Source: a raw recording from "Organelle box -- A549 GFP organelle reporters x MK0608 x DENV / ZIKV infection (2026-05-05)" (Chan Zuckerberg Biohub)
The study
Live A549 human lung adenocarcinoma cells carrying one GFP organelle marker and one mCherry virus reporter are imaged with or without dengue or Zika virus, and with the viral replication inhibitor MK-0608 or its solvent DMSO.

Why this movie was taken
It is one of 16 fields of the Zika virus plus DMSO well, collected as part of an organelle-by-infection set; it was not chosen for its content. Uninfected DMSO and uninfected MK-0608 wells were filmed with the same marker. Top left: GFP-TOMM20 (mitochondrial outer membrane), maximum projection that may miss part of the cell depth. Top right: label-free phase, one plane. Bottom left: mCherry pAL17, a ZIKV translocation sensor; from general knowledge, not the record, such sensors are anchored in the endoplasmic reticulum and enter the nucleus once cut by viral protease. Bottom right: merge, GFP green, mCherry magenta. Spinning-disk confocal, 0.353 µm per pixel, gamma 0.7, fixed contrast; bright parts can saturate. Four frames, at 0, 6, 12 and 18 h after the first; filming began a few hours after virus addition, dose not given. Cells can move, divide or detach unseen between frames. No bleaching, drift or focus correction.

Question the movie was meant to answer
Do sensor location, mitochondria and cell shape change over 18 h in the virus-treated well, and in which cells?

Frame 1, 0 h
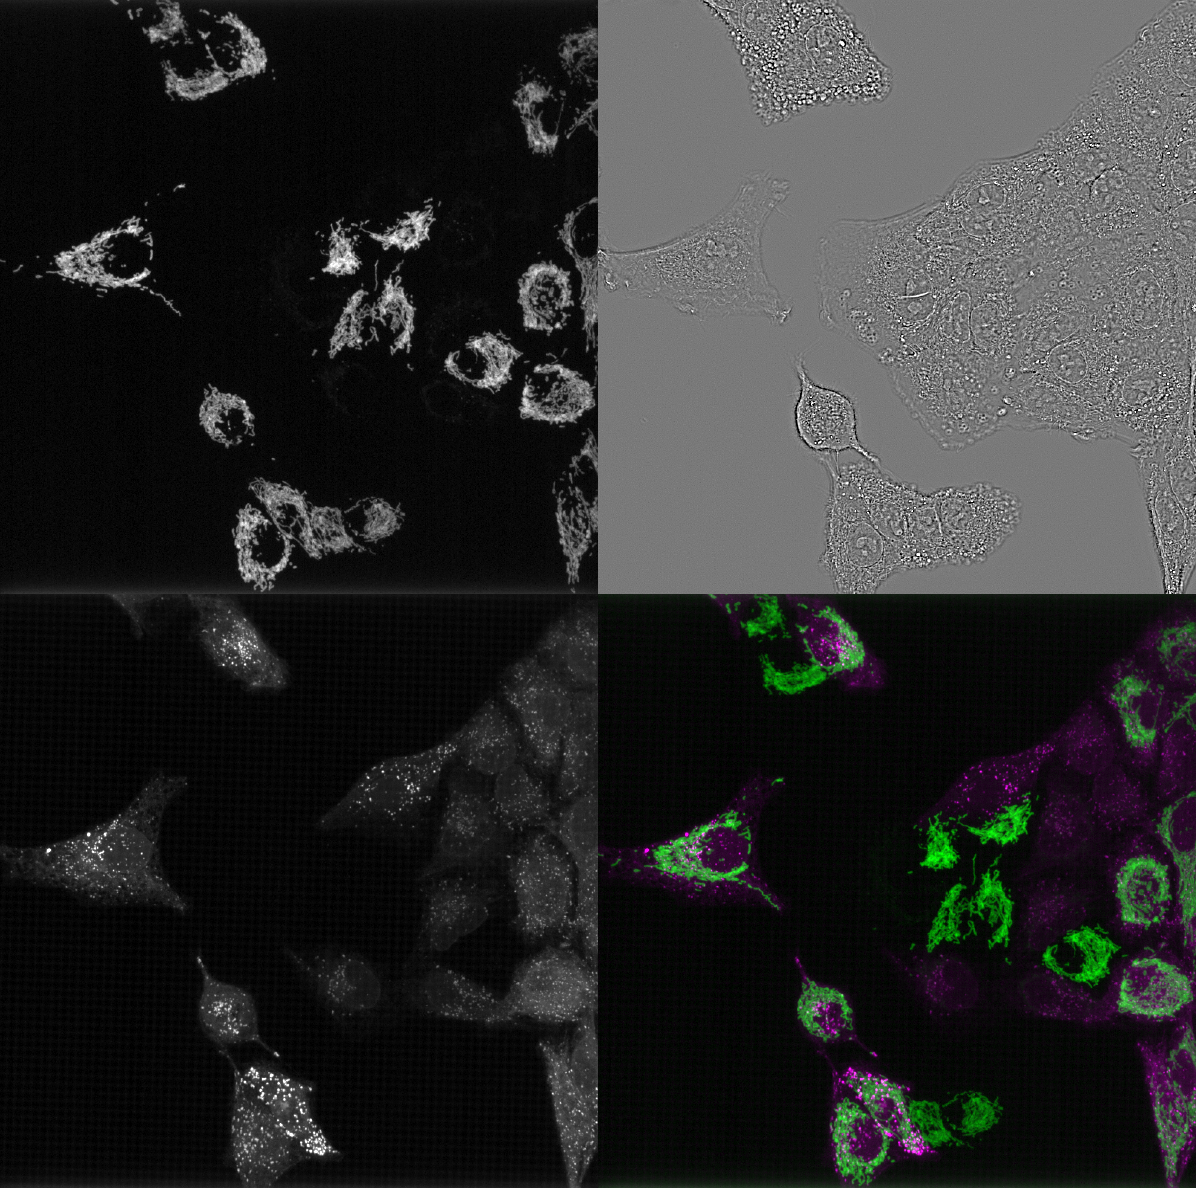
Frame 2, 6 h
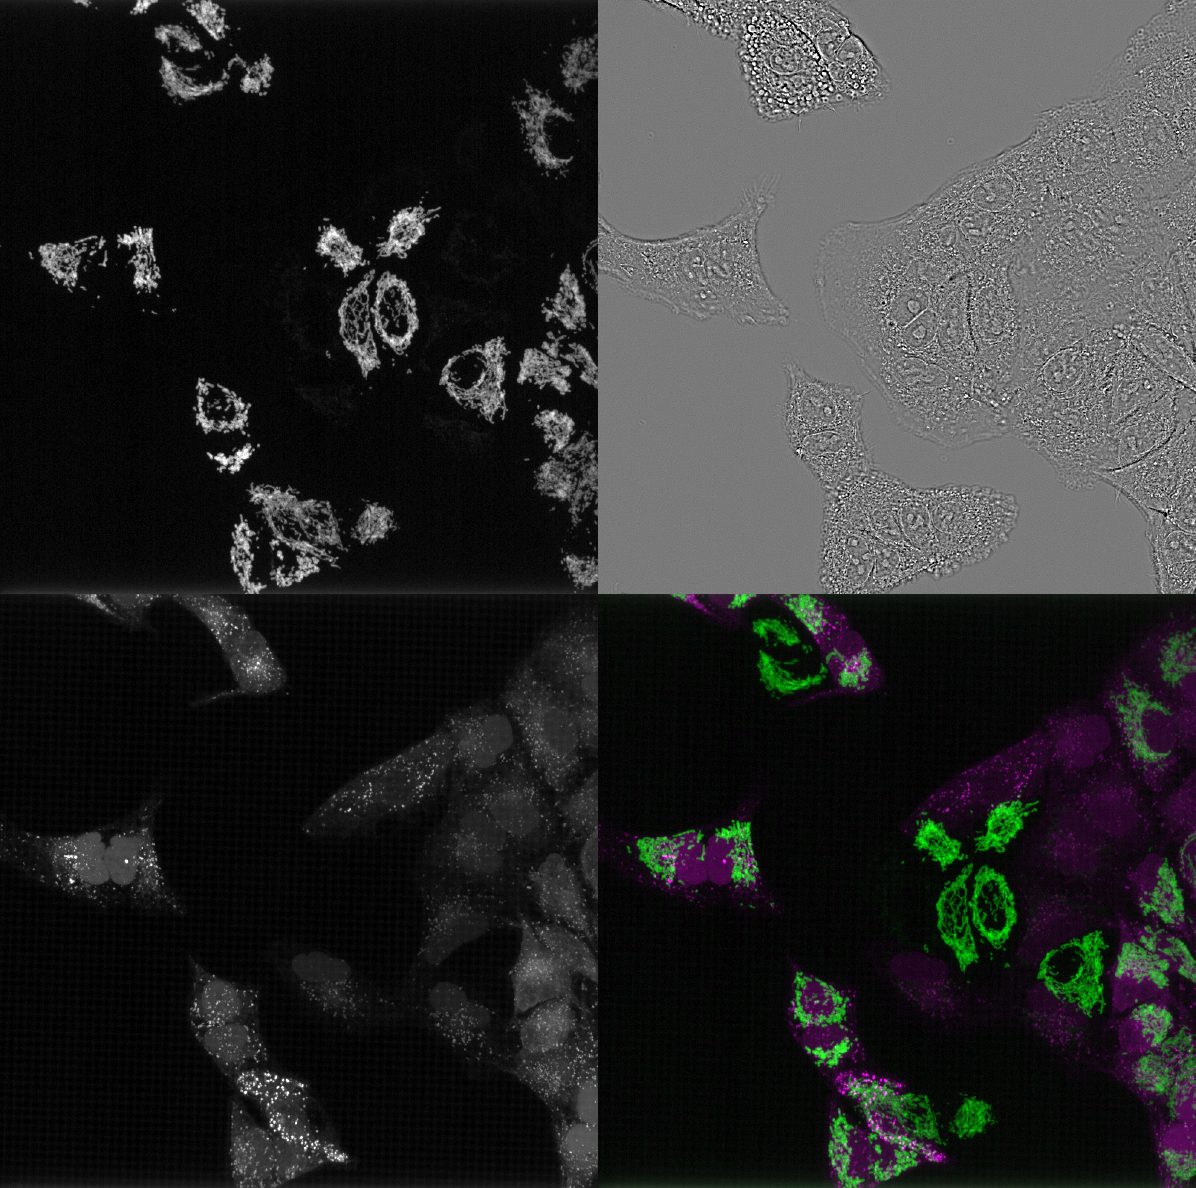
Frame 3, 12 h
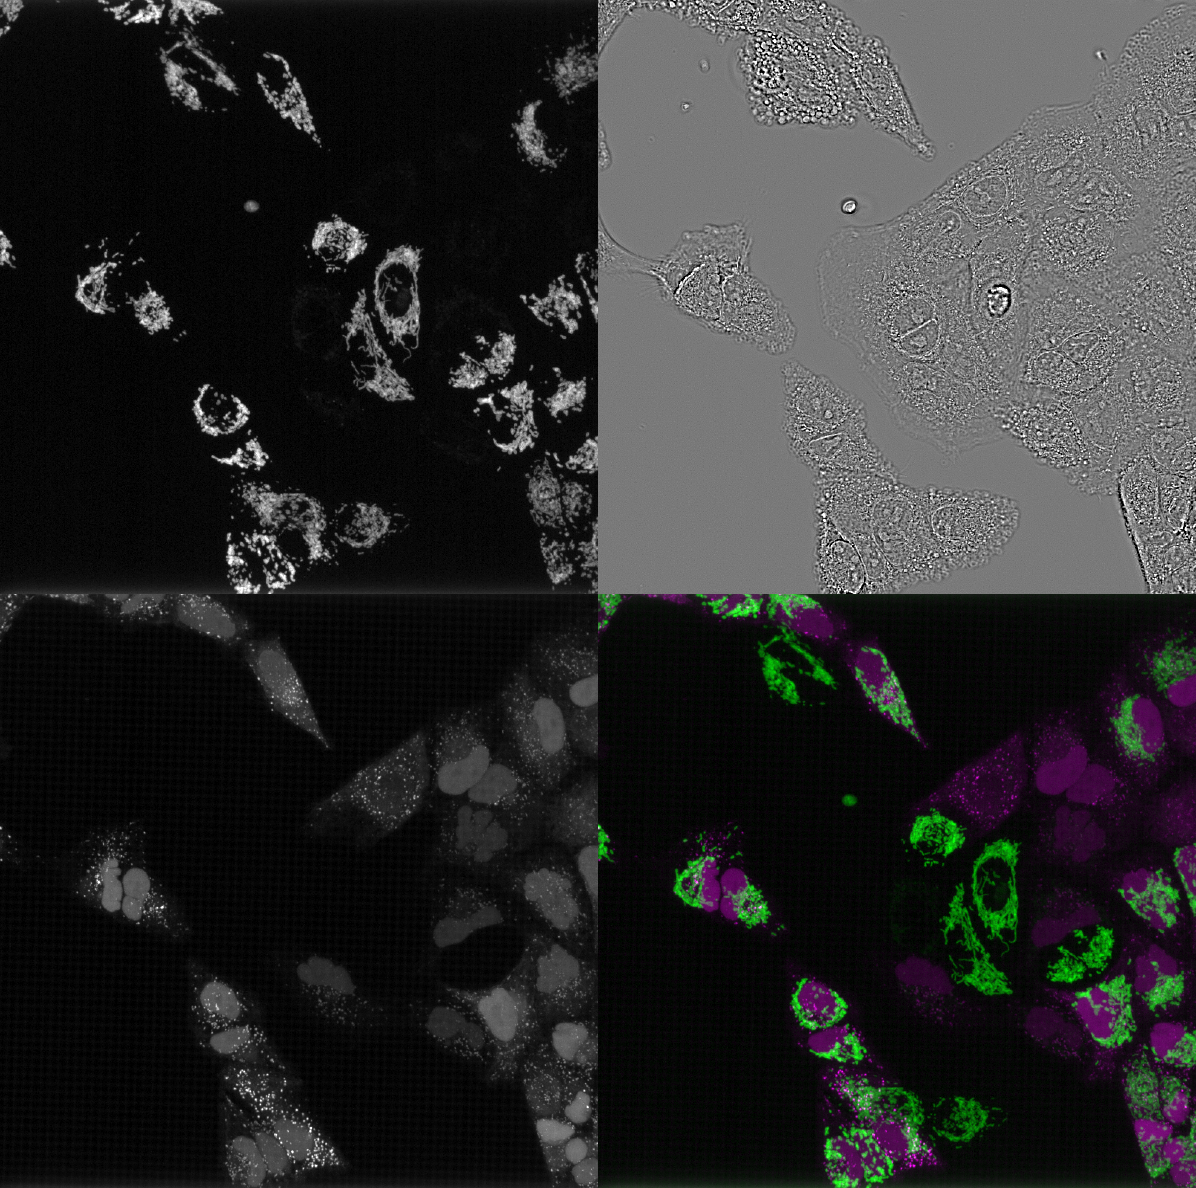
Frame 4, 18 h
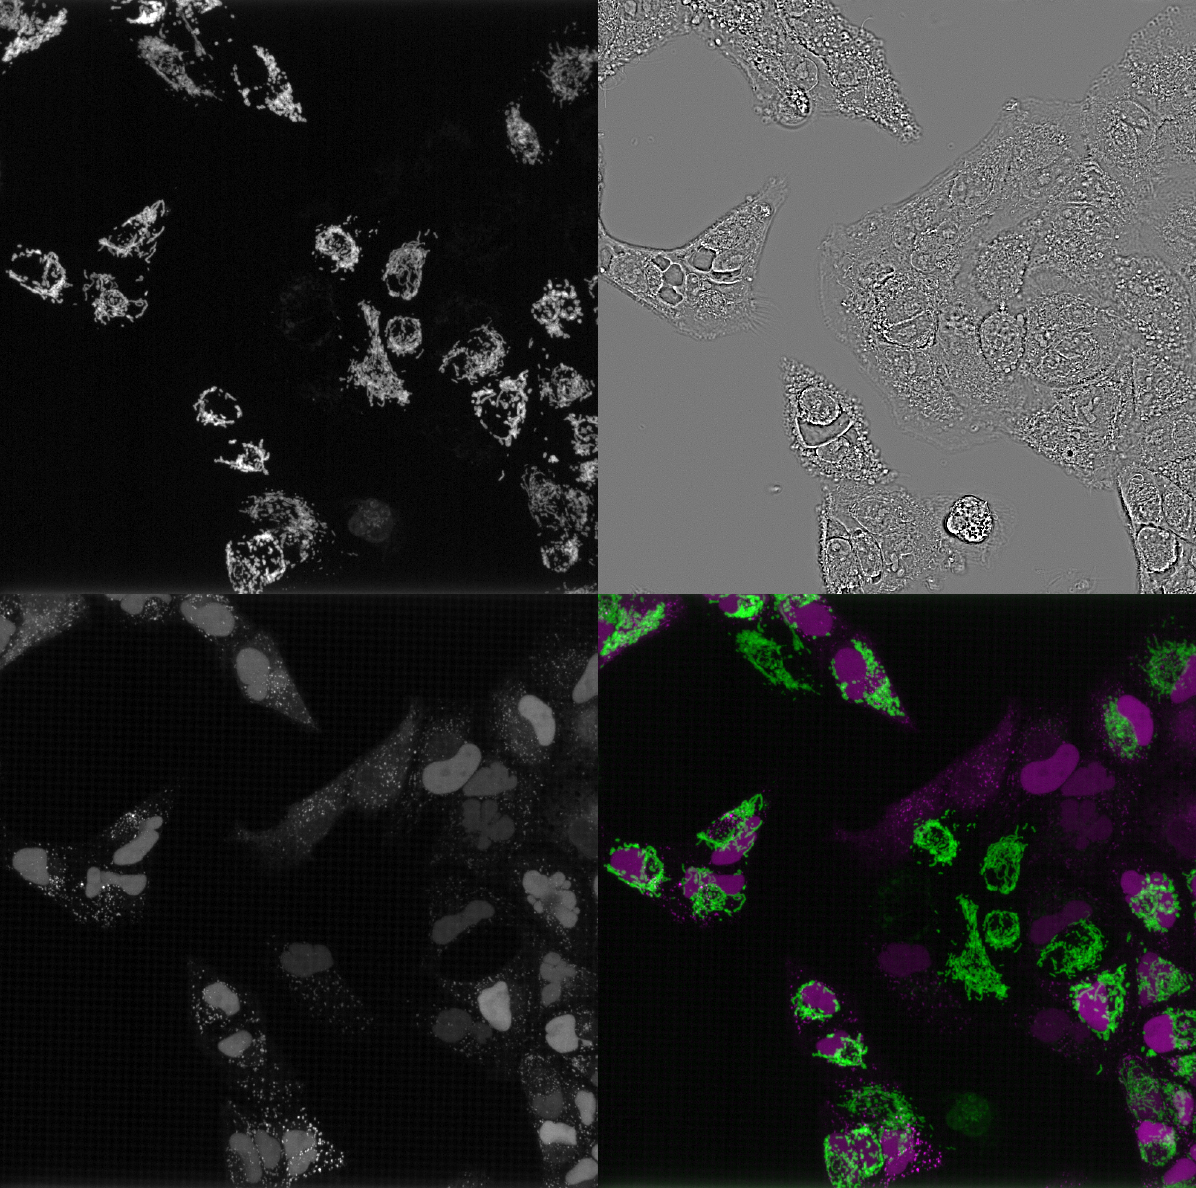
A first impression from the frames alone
Smooth, clear compartments subdivide sensor-positive groups late in the course. At 18 h several sharply bounded, granule-free compartments lie beside the nuclei or between cells, and in the left group they pack together like foam. Curved boundaries there may already be present at 12 h, after nuclear sensor became clear. My notes record similar compartments in two other fields of the infected well and none in three uninfected fields. Large ER-derived vacuoles are known in other Zika-infected cells, so these cells may be starting to vacuolate while still attached and with distinct mitochondria. Gaps between retracting neighbours, or nuclear outlines gaining phase contrast, remain possible.

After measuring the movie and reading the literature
Clear pockets open among Zika-exposed cells at 18 h
At 18 hours, 13 smooth clear pockets about 5-9 micrometres wide were marked beside and between lung cells in three of three fields from one Zika-treated well, and none in three uninfected fields; they tend to lie midway between nuclei, but whether they are gaps between cells or vacuoles inside them is untested.

The tests that would decide what these pockets are, a fluid-phase dye and membrane and ER markers in z-stacks, cannot be run on this material. Nor can the effect of virus be separated from a well effect, with one well per condition and no infected plus MK-0608 field.

What is seen is solid. At 18 h, the left group of three nuclei holds about five smooth, walled polygons and the lower pair holds one crescent. Phase texture inside is far smoother than cytoplasm and the grey level is close to medium. Sensor and TOMM20 are near background, so they are neither nuclei nor mitochondrial regions. Two details of the first report fail: the lower-corner bodies are rounded cells, and clear pockets were absent at 12 h, 0 of 156 shuffled tiles. They therefore become visible between 12 and 18 h.

I marked 13 pockets in 115 last-frame tiles from three of three infected-well fields (5, 5 and 3), and 0 in 105 from three of three uninfected fields. Ambiguous tiles were left out, including two uninfected ones at 0 h, and uninfected cells at one image edge had round vacuoles at 0 h. I was the only reader and had seen the fields.

I favour spaces between retracting cells (about 55%). The 13 pockets lie nearer the midline between two nuclei than random cell points (median ratio 0.18 against 0.41, p = 0.005), and 10 of 13 have two nuclei within 10 um. However, other smooth tiles in the same frames differ less (0.31, p = 0.10), three pockets are off the midline, and an earlier border at the same spot is clear in only 2 of 13. Intracellular vacuoles remain a serious rival (about 33%).

Projection cannot create the pockets because phase is a single plane; phase reconstruction may sharpen their walls.

The record reports nothing of this and has no paper. The nearest opened paper shows intracellular vacuolation in Zika-infected myoblasts at 48 h. Late rounding of Zika-infected A549 and junction loss with a related virus are also known. What is left as new is the timing, shape and position of the pockets in these live cells, so this is a new case of a known kind. Imaging every 10-15 min from 12 to 18 h with a medium dye would settle gap against vacuole.

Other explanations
1. Large intracellular vacuoles (ER-derived or other), about 33%. For: sharp walls, foam-like packing, one near-round pocket in F4_2 (x 121, y 425), no visible earlier border in most, and Zika vacuolation known in other cells. Against: mostly single angular or crescent spaces near the midline between nuclei. Dark sensor and TOMM20 fit both readings.

2. Thin organelle-poor cytoplasm left as organelles contract, about 8%. Bright walls on all sides argue against it; one plane cannot exclude it.

3. Nuclear outlines gaining phase contrast, under 2% for the 13 pockets: sensor 10-22 inside, against 88-98 in main-field nuclei. Together with rounded cell bodies it explains the lower-corner outlines.

4. Crowding, focus or phase reconstruction alone, under 5%: two of three uninfected fields are denser than two of three infected fields and lack the pockets. A well effect other than virus remains possible.

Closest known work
Nearest opened: PMC7508361 (passages). Zika-infected human myoblasts show strong cytoplasmic vacuolation by electron microscopy at 48 h, called paraptosis-like; it cites Monel 2017. Same: virus and clear compartments. Differs: cell type, time, and vacuoles shown to be intracellular.

PMC9431523 (passages): Zika-infected A549 cells lose impedance from about 24 hpi with rounding and detach by about 60 hpi. Same: virus, cell line, late rounding. Differs: bulk readout; no clear pockets in the passages read.

PMC3722119 (passages): Japanese encephalitis virus reduces junction proteins and barrier function late in infection. Same: a flavivirus loosening epithelial borders. Differs: virus, cells, no such pockets in the passages read.

PMC7381349 (opened): organelle reorganisation in Zika infection; no match for vacuoles.

Not opened: PMC5470047 (Monel 2017; unavailable). Abstracts only: PMC9228372 (NS1 and junctions); PMC7697661 and PMC9555206 (vacuoles in Zika-infected neural progenitors).

Left as new: only the timing, shape and position of clear pockets in live sensor-bearing A549 cells.

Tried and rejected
Strict flat-region detector: 2 of about 6 visible pockets. Closed-wall detector: none of them. Both dropped; not used as evidence of absence. The lenient detector marked five of the six pockets and was paired with shuffled review. Five bleb tiles from F4_10 were excluded. Fluorescence inside pockets does not separate gap from vacuole. The position test was significant against random points and not against other smooth tiles. A check that every pocket replaces an earlier border failed: clear in 2 of 13.

